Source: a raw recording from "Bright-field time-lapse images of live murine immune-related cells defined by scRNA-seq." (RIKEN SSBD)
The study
The depositors filmed single live mouse cells, isolated each with an automated cell picker and profiled it by single-cell RNA sequencing, which gave its type. One set covers three cell lines (T cell, leukemia, hematopoietic progenitor); the other covers primary peripheral blood mononuclear cells (CD4+ T, CD8+ T and B cells).

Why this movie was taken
It is one of many recordings in the blood-cell set, made to pair label-free images with sequencing-defined types, and was not chosen for any event. It shows one primary CD8+ T cell; no treatment, stimulus or control is recorded, and medium, temperature and substrate are unknown. Greyscale bright field, Nikon Ti2-E, 20x objective, one focal plane; brightness is optical contrast and depends on focus, not a reporter. 30 frames, 1 min apart, 0 to 29 min. The field is a 32 x 32 µm crop, enlarged 4x (0.08 µm per pixel as shown; original 0.32 µm), with fixed contrast and no frames dropped or averaged. The crop appears to be re-centred on the cell in each frame (inferred), so travel cannot be measured.

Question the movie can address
What do the outline, size, internal texture and optical contrast of this cell look like over 29 min, and do they change?

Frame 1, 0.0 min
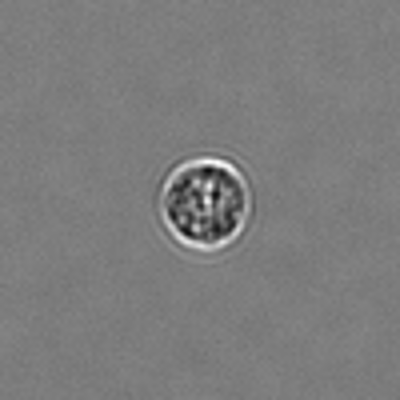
This is a single mouse CD8+ T cell, the lineage that kills infected or tumour cells once its receptor recognises peptide on MHC class I. In a resting blood CD8+ T cell, a compact, chromatin-dense nucleus typically fills most of the volume. A thin shell of cytoplasm holds a few mitochondria and other organelles, and a cortical actin layer beneath the membrane holds the cell round and supports short microvilli. Chemokine or integrin signals normally make such cells polarise into a leading edge and a uropod; antigen makes them spread, then enlarge over many hours. No stimulus is recorded here, so the recording probes the cell's unprompted shape and internal organisation, later paired with its transcriptome.

The cell now looks unpolarised and probably quiescent: it is nearly circular and about 7 µm across, a size expected of a small resting lymphocyte, with no lamellipodium, uropod or bleb. Its unbroken refractile rim suggests an intact surface, though one image cannot prove viability. The mottled interior probably combines clumped chromatin with overlying organelles, but without a label, and with texture that depends on focus, neither the nuclear border nor any single granule can be identified. No neighbour touches it, so nothing visible offers contact-dependent stimulation.

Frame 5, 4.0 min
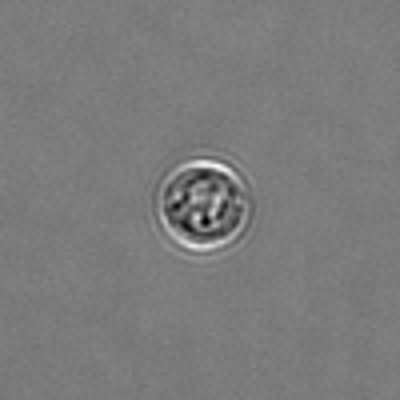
The T cell is travelling while it keeps its round, unpolarised form. Read against the faint fixed pattern of the background, it covers about 26 µm in 4 min on a nearly straight course, 5 to 8 µm each minute; a settled CD4+ T cell from the same set, read the same way, stays put. In lymph nodes T cells crawl at 12–15 µm per minute [PMC6743022], but this one shows no sustained front or uropod, and free diffusion would give steps of about 4 µm in random directions. It is therefore probably a loosely held cell carried by slow flow or a tilted surface. Its diameter stays near 7 µm and the outline flattens only slightly and briefly at 1 and 3 min, so cortical tension still appears to balance internal pressure evenly.

The interior is recast in most minutes, although the coarse pattern at 2 min is still recognisable at 3 min. Condensed chromatin would not normally reorganise so widely in a minute, so the cell is probably turning as it travels. Rolling without slip at this speed would turn it by about 100° per minute, and thermal motion by tens of degrees; the pattern kept from 2 to 3 min implies that it can also slide. Organelle movement and small focus shifts could add to the change. The rim is now fainter along one side, but the intact outline and retained internal contrast argue against rupture; local surface shape or tilt is likelier.

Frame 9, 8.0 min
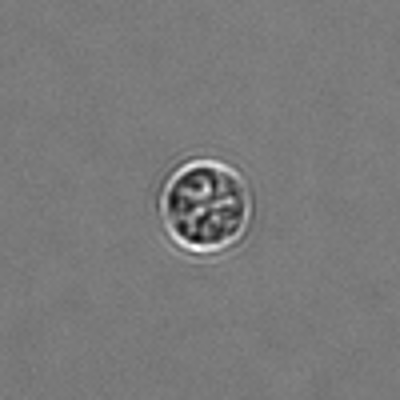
The T cell keeps drifting on the same heading, about 16 µm in 4 min, but it slows from 6 to 3 µm per minute and still shows no front or uropod. Its surface flexes slightly: one side has a shallow dent at 6 min, the opposite side is flattened at 7 min, and the outline is nearly circular again by 8 min. Carrying a single dent halfway round in one minute would need a faster turn than even rolling without slip at its present speed. These are more likely separate features, either brief local changes in actomyosin tension or fixed surface irregularities turning into profile. Neither grows into a protrusion, and the diameter stays near 7 µm, so there is no sign of spreading, swelling or shrinkage.

The rim that was faint at 4 min was already more continuous at 5 min, supporting surface shape or tilt over membrane damage. Inside, fine mottling gives way to a curved band and a straighter one by 8 min. Chromatin folds or elongated mitochondria seen from a new angle could produce these bands, as could a small focus change, so they do not establish that the contents have reorganised.

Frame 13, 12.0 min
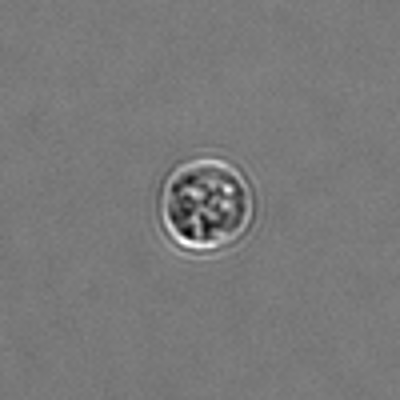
The T cell holds its resting form as it drifts on: it is still round, about 7 µm across, and without a front, uropod or bleb. Averaged around the rim, its diameter varies by only about 1%, or roughly 3% of volume, from 8 to 12 min. This stability suggests that its ion pumps and channels are keeping water balance steady while the cortex resists deformation, although a focus change could hide or mimic shifts of that size. It covers another 15 µm on nearly the same heading, at 2 to 6 µm per minute.

The interior is recast every minute without a trend. Paired bright spots and a compact dark spot at 10 min give way to branching bands at 11 min and separate bright patches at 12 min. The pattern is lost even from 8 to 9 min, when the cell moves only about 2 µm, so rolling along the surface cannot be the whole cause. Thermal tumbling probably contributes, with organelle motion and focus. A granule, vacuole or chromatin clump could make such spots, but none can be followed long enough to identify it. At 12 min one side is slightly flattened and its rim weaker, much like the earlier transient irregularities, so it is not yet evidence of polarisation or damage.

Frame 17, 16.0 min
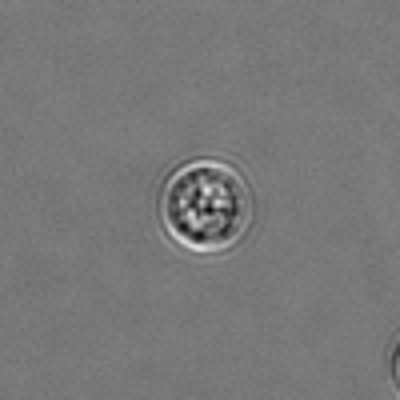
The T cell stays unpolarised while its drift picks up again, about 25 µm in 4 min, but its outline is not perfectly rigid. It lengthens along one axis by at most about a tenth at 15 min, then is nearly round again by 16 min. A cortex under tension would restore the shape this way, although an uneven cell turning its longer profile into view would look similar. No front, uropod or bleb follows, and the size stays near 7 µm.

The rim weakened at 12 min is strong again at 13 min, apart from a tiny notch, which argues against lasting damage. From 13 to 16 min the rim then fades around the whole cell by about a third, with no change in diameter, so the cell has probably shifted slightly in height or focus. It is faintest on one side, where a pale crescent lies between rim and textured interior at 16 min. An off-centre nucleus beside clearer cytoplasm could produce this, but so could tilt or focus. The internal pattern still changes without direction.

The edge of another object, probably a cell, enters the crop at 16 min, roughly 15 µm from the T cell's surface. That is too far for direct contact. It lies broadly ahead on the T cell's course, so the T cell's own travel has probably brought it into view.

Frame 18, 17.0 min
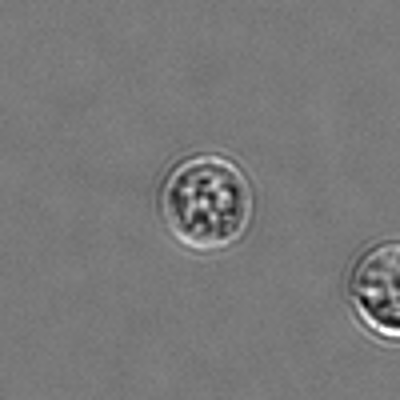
The T cell is carried toward the object first glimpsed at 16 min, which proves to be another round cell. Although partly cropped, it appears about the same size, consistent with a small lymphocyte, but its type is unknown. The gap between their surfaces shrinks from about 15 to 9 µm in one minute, while the T cell moves about 7 µm on its established course and the neighbour shifts by probably no more than 2 µm. The approach is therefore mainly the T cell's own travel. Lymphocytes can crawl that fast, but the T cell is round, about 7 µm across and without a front or uropod, so drift remains likelier than migration. A neighbour that stays behind is probably held more firmly to the surface.

The T cell does not deform toward its neighbour, and they remain too far apart for receptor contact; soluble signalling cannot be seen. Its faint rim is clearer again and the pale crescent has narrowed, favouring tilt or focus over a fixed clear zone of cytoplasm. The interior is again rearranged without direction.

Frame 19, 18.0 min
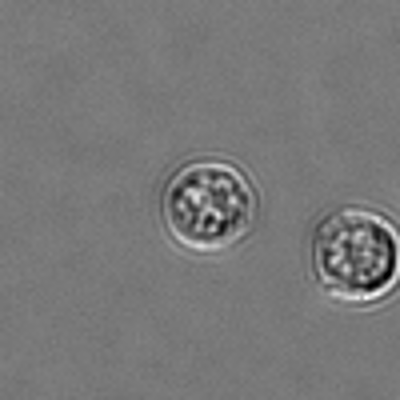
The two cells keep drawing together without either adopting a migrating shape: the gap between their surfaces falls from about 9 to 5 µm. The T cell contributes about 3 µm of travel on its usual heading and the neighbour probably about 2 µm, which thermal motion of a loosely held cell could supply. Five micrometres still far exceeds the reach of short microvilli, so receptors cannot yet engage.

The neighbour is now almost entirely in view, confirming a round cell of about 7 µm. Its strongly contrasted edge now extends to the side away from the T cell, and its rim is broken on the near side. Rolling of an uneven, perhaps tilted cell probably explains this better than a directed response, although cropping hid part of it before.

The T cell is slightly flattened and faint-rimmed toward the neighbour. It extends nothing, and similar flattening came and went when it was alone, so this is not evidence of recognition.

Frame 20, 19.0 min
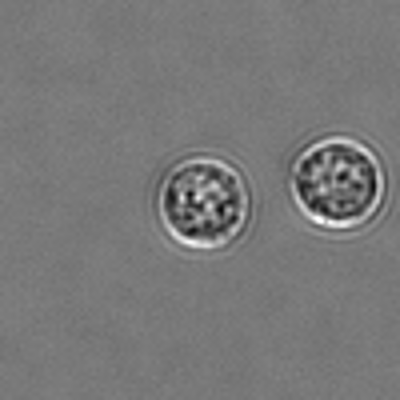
The T cell is drifting past its neighbour: it moves about 6 µm on its established heading while the neighbour shifts by only about 1 µm. The gap narrows only from about 5 to 4 µm because the T cell's course runs largely alongside the neighbour rather than straight at it. An unchanged heading this close to another cell argues against directed homing. Neither cell has a front or uropod, so passive drift still fits the T cell better than crawling, and receptor contact is still out of reach.

The neighbour's broken rim is now almost continuous and its heavy edge contrast has evened out, supporting tilt or rolling over membrane damage. The T cell's near side has also rounded up and its rim there is clearer, so its flattening was again transient. Because both rims became more even together, a small focus change may contribute. The T cell remains about 7 µm across, with its interior again rearranged.

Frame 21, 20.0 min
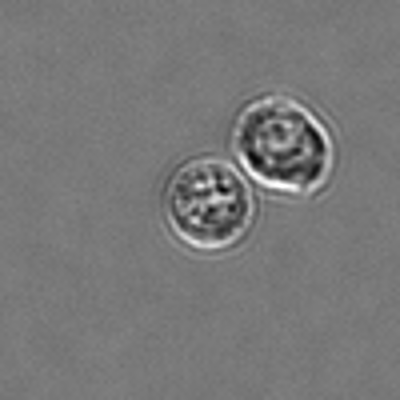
The T cell's drift brings the two cells together: it moves about 6.6 µm and the neighbour nearly 3 µm, and the gap between their surfaces closes from about 4 µm to less than about 0.5 µm, roughly the limit these images can resolve. Microvilli could now bridge it, so receptor contact is possible for the first time, though neither adhesion nor signalling is visible. A chance encounter during passive drift suffices.

The neighbour is no longer round. It is about 8 by 7 µm, longest across the line joining the cells, with a blunt corner and a rim break away from the contact. Its far side is flattened too, so pressing against the T cell cannot alone explain the shape. Cortical contraction or an uneven cell turning are both possible; one frame cannot establish polarisation.

The T cell stays round, about 7 µm across, and does not spread along its neighbour as it would in a broad immune synapse. Its interior keeps much of last minute's pattern, but turned by about 65° in the image plane with the spots holding their relative places. This is direct evidence that the cell can turn as a rigid body, so the rapid pattern changes need not mean that its contents are being rearranged.

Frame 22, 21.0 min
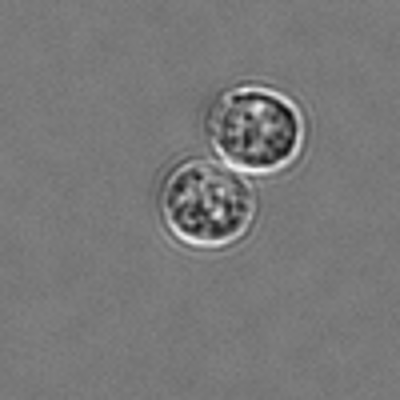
The two cells are now probably touching: their rims merge along a short stretch, and their centres are about 7 µm apart, one cell diameter. Their relative movement drops from about 6 to 2 µm, yet the T cell does not slow: it advances about 5.5 µm, and the neighbour moves roughly 3.5 µm in nearly the same direction. The T cell is therefore probably pushing its neighbour along, although brief adhesion or a shared flow could also carry them together. The pair's axis turns by about 15°, as the T cell slides or rolls around the neighbour.

The T cell is very slightly flattened near the contact, with its rim hard to trace there, perhaps because the cells overlap in projection. It does not spread or polarise. Both interiors look different again, so there is no evidence that contact has stopped the cells turning.

The neighbour's blunt corner is gone and that rim break has closed, favouring an uneven cell turning, or a transient contraction, over polarisation. A low-contrast cap now interrupts its rim beside the contact. A small bleb could look like this, but so could tilt, as with the T cell's passing crescent.

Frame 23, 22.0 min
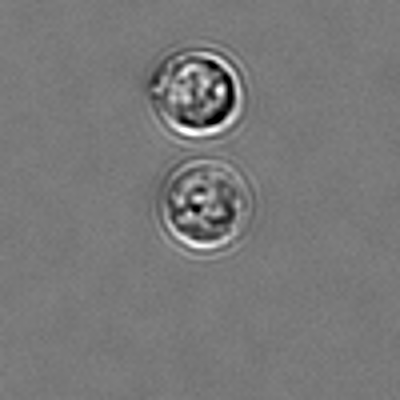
The T cell has left its neighbour after, at most, a brief contact: it moves on by about 6 µm while the neighbour shifts by only about 1 µm, and about 2 µm of clear medium now lies between their surfaces. Its speed and heading barely change through the encounter, so any attachment was too weak to hold it against its drift. No stable synapse formed; when antigen is plentiful, T cells typically arrest on the presenting cell, whereas weaker signals allow transient contacts [PMC6743022]. Even brief microvillar contacts with an antigen-bearing cell can trigger calcium entry [PMC8222282], which would leave no visible trace here.

The T cell shows no lasting imprint: its near face is round again, it stays about 7 µm across, and no tether or uropod is visible. Its interior is again rearranged, and a pale crescent lies along one flank, like the transient one at 16 min and on the same side of the field.

The neighbour's low-contrast cap persists on nearly the same side, now as a small, contrasted bump that does not face the T cell. This favours a bleb, surface projection or adhering particle over tilt alone, although its cause remains unknown.

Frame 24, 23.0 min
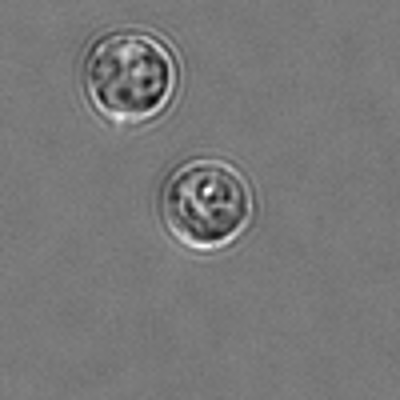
The T cell keeps drawing away and shows no sign of re-engaging: the gap between their surfaces widens from about 2 to 5 µm, again beyond microvillar reach. It travels about 4 µm on its established heading, while the neighbour shifts by roughly 2.5 µm the other way, perhaps settling back or moving thermally. With neither cell polarised and no tether between them, the T cell's passive drift still fits better than active retreat.

The T cell stays round and about 7 µm across. Its pale flank crescent is gone and its rim is nearly continuous, supporting tilt over a fixed clear zone of cytoplasm. A compact bright spot beside an oblique band now stands out inside, but cannot be matched securely to the bright-and-dark spot of a minute ago.

The neighbour's bump is probably now the small bright point roughly 80° around its edge. If it is the same structure, the cell has rolled, somewhat more than typical thermal rotation but plausibly so. Loss of the bump and appearance of another cannot be excluded.

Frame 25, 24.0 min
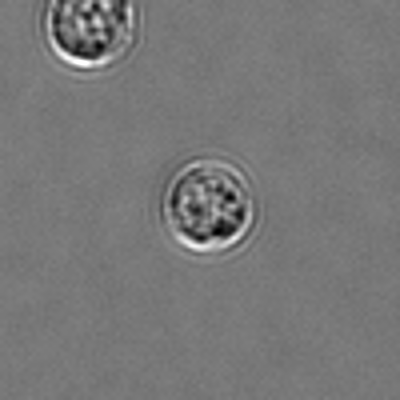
The T cell has carried itself well clear: the gap between the surfaces doubles from about 5 to 10 µm as it travels about 6 µm almost directly away, while the neighbour moves by only about 1 µm. The T cell's steps are too large and too consistent in heading for diffusion, and without polarity crawling is unlikely, so slow flow or a tilt of the surface remains the best explanation. The neighbour's near standstill then implies firmer attachment, not a lack of flow.

The T cell stays round and about 7 µm across, with no spreading or uropod three minutes after the probable contact. Its compact bright spot is gone, and dark patches now cluster along one flank. Turning or a focus shift would explain this more readily than a granule dissolving. A tiny notch in the rim resembles the one at 13 min.

The neighbour's bright point is no longer visible. It may have rolled out of profile, detached or been cropped, so its nature remains unresolved.

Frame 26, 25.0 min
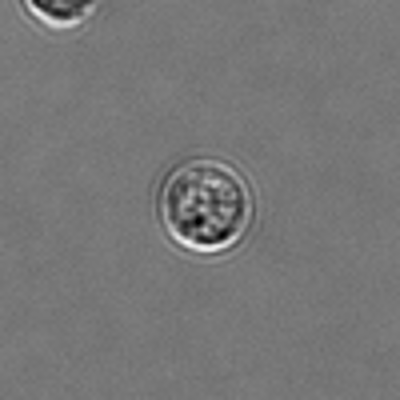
The T cell drifts on unpolarised, and the gap behind it widens from about 10 to 14 µm. It moves about 8 µm this minute, among its fastest steps, yet the separation grows by only about 4 µm because the neighbour also shifts, by roughly 4 to 5 µm in broadly the same direction. Two round cells moving the same way without a front fits a gentle flow that has now also moved the less mobile neighbour. Only a sliver of the neighbour remains in view, so its shape and the fate of its bright point can no longer be checked.

Four minutes after the probable contact, the T cell is still round and about 7 µm across, with no spreading, front or uropod. If its receptors engaged at all, they triggered no visible shape response. The tiny notch has gone, so it was probably a surface irregularity or optical detail rather than damage. The dark patches along one flank have given way to a compact dark spot and a separate dark margin, again without a traceable structure. Both cells' rims are brightest on the same side, which suggests shared optics rather than cell polarity.

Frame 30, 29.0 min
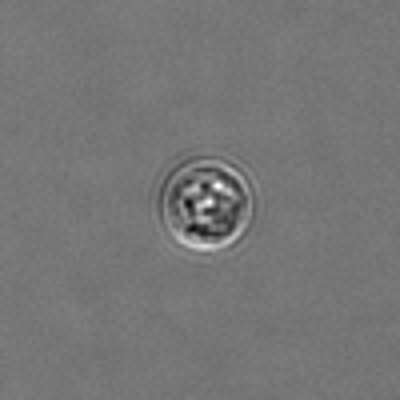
The T cell ends the recording in the form in which it began: alone in view, round, about 7 µm across, and without a front, uropod or bleb. It is still drifting, covering about 27 µm in the last 4 min and about 155 µm in all on a nearly straight course. The neighbour is out of the crop by 26 min and does not return. Eight minutes after the probable contact there is still no spreading and no lasting slowing, so the encounter had no visible effect on shape or travel, although calcium or transcriptional signalling would be invisible here.

The interior keeps changing without direction, from a paired bright and dark spot at 26 min to parallel bands at 27, a curved band at 28 and separate clumps at 29. Meanwhile, the rim stays brightest on the same side. A surface feature should turn with a tumbling cell, so this supports optics over polarity.

The pale crescent seen at 16 and 22 min is not clearly present now. Both times it lay on the same side of the field, which, in a cell that turns, suits tilt or optics rather better than an off-centre nucleus. Overall, a quiescent, loosely held lymphocyte carried by slow flow or tilt remains likeliest; the steady outline fits an intact cell but cannot prove viability.

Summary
A resting CD8+ T cell keeps a round body through cortical actomyosin tension and controlled water balance, with a dense nucleus typically filling most of it. It normally polarises or spreads only when chemokine, integrin or antigen signals reorganise the cortex. This cell stays round and about 7 µm across from 0 to 29 min, a size that fits naive T cells (about 209 µm³ in humans [PMC10225623]). It shows only brief dents or flattening (6–7 min) and a slight elongation (15 min), with no sustained front, uropod, bleb or spreading. It is not stationary: read against the faint fixed background, it travels about 155 µm on a nearly straight course, at about 6 µm per minute. With no polarity, it is probably carried by slow flow or a tilted surface. It also turns, so its internal pattern changes in nearly every minute, with organelle motion and focus contributing.

This travel brings it past a second round cell of similar size, type unknown. The neighbour appears at 16 min, is within resolution at 20 min, probably touches at 21 min, is parted by 22 min and is out of view by 26 min. The neighbour mostly stays within a few micrometres of one place, except when it moves along with the T cell during contact (20–21 min) and again at 24–25 min. The T cell shows no lasting change in shape or course, although molecular signalling would be invisible.

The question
The movie answers clearly for outline and size and partly for the rest. All frames show a nearly round cell about 7 µm across. Averaged around the rim, diameter varies by about 1% (roughly 2–3% of volume), with no swelling or shrinkage that can be told from focus. The texture is mottled, with spots and bands that differ in most frames (compare 0, 23 and 29 min). It is partly kept from 2 to 3 min, and from 19 to 20 min after a turn of about 65°. Optical contrast does change: rim contrast falls by about a quarter between the first and last ten minutes, mostly after 13 min, while interior contrast does not fall, probably reflecting a shift in height or focus. One focal plane cannot fully separate turning, focus shift and true reorganisation. The movie cannot establish viability, activation or what distinguishes a CD8+ T cell from other lymphocytes.

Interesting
1. The interior loses its recognisable pattern in most minutes while the outline holds, but from 19 to 20 min it turns as a unit. A settled CD4+ T cell and a CD8+ T cell of the same set that stay in place keep most of their pattern from minute to minute. Turning therefore probably explains much of the change, and single-frame texture may be an unstable signature to pair with a transcriptome. Confidence is moderate to high. Imaging every second in several focal planes, with fixed and ATP-depleted cells as controls, would separate turning from active transport.

2. The T cell moves steadily without polarity. A round CD8+ T cell and a B cell in other recordings of the set also move in broadly the same direction, while settled cells do not, so flow or tilt is likelier than crawling. Confidence is high in the travel and moderate in its passive cause. Inert beads in the same well, or turning the plate, would decide.

3. The T cell meets a neighbour at 20–21 min and is free by 22 min, without slowing, and the neighbour moves with it during contact. This could be a passive collision that pushed the neighbour, or weak, non-productive adhesion. I am confident that no lasting contact formed, but unsure about receptor engagement, since brief microvillar contacts can trigger calcium entry [PMC8222282]. Calcium imaging with integrin blockade would test for signalling and adhesion.

